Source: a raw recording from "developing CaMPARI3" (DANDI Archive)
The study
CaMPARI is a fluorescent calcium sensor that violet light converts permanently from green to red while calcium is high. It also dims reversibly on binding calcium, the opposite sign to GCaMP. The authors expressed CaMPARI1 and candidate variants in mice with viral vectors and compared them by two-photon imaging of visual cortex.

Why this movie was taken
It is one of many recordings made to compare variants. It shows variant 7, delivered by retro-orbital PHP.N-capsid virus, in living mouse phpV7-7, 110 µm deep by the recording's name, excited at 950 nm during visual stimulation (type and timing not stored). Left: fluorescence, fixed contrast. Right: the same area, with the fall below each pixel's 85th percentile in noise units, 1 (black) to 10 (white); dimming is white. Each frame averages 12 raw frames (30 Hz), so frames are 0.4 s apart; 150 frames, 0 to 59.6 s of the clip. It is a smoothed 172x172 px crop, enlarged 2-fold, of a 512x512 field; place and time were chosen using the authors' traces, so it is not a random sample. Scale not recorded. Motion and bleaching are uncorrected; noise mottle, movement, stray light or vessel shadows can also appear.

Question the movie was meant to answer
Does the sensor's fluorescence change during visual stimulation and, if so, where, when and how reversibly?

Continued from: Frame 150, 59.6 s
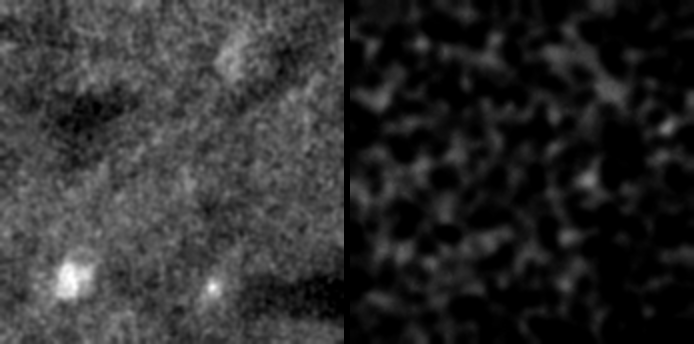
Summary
In cortical neurons, spikes open voltage-gated calcium channels, and pumps and exchangers then remove the calcium. CaMPARI variant 7 reports this in reverse, dimming as it binds calcium and brightening as it releases it.

Most of this tissue stayed near its calcium-poor state. One large bright body, possibly a soma, lost about 15% of its brightness above the surrounding tissue near 20 s and again from 25 to 27 s. It then dimmed steadily from about 28.4 s, was about 34% down by 31.6 s, held near that level to 33.2 s, and was still 13% down at 36 s; it was back near baseline only at about 41 s. A weaker episode began during a tissue-wide dip at 48.4 to 49.2 s, reached 25% at 50 s, lingered until about 53.6 s and was gone by 55.6 s. Both probably report calcium entry outpacing clearance, with slow sensor unbinding stretching the recovery. The smaller body also dimmed in both episodes, by at most 20%, and at other times too. A neuropil patch near the small dark gap dimmed for about 5 s around 50 s. The neuropil dimmed together by 1 to 4% several times, for example around 8, 14, 38 to 40, 46, 49 and 58 s.

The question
The movie answers this partly. Fluorescence does change, locally and reversibly. The clearest evidence is the large body at 31.6 s compared with 41 to 45 s. It stays in place, and its brightness falls in the same proportion from centre to edge, which rules out sideways displacement and argues against simple defocus; an axial contribution is still possible. The change at 50.0 s is weaker and starts with a shared drop, but it outlasts that drop and also reverses. Return to brightness rules out bleaching or permanent conversion as the main cause. Neuropil dips cannot be assigned to calcium: calcium-insensitive GFP also dims in mouse V1 when gratings appear, and its signals follow vessel dilation (PMC12119086). Without stimulus times, no change can be called visually driven.

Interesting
1. The large body's main event rose over about 3 s and recovered with a time constant near 5 s. CaMPARI1 in vitro releases calcium at 0.29 per second, about 3.4 s (PMC6202339), so the sensor may set much of this pace and the calcium itself may have been briefer. A long spike train or a slow glial calcium event could also fit. Confidence is moderate that it is calcium and low on cell type: the body looks solid, whereas somata in a shallower recording from the same mouse look hollow. Measuring variant 7's kinetics, with a cell-type marker and cell-attached recording, would test this.

2. The bright structures responded unequally. The large body dimmed most; the smaller body dimmed about half as much and recovered out of step with it; the upper structure dimmed only with the tissue near 49 s. They may differ in activity, or the smaller ones may be processes more sensitive to focus. Confidence is moderate in the difference and low in its cause. A volume stack and repeated timed stimuli would help.

3. The neuropil's shared dips recur irregularly, and the tissue is darkest at 49.2 s. They could reflect cortical state, but more blood absorbing light, or movement, would dim this inverse sensor too. The same doubt applies to the patch near the small dark gap. Confidence is low. Imaging a calcium-insensitive fluorophore while tracking vessel diameter and locomotion would separate these.

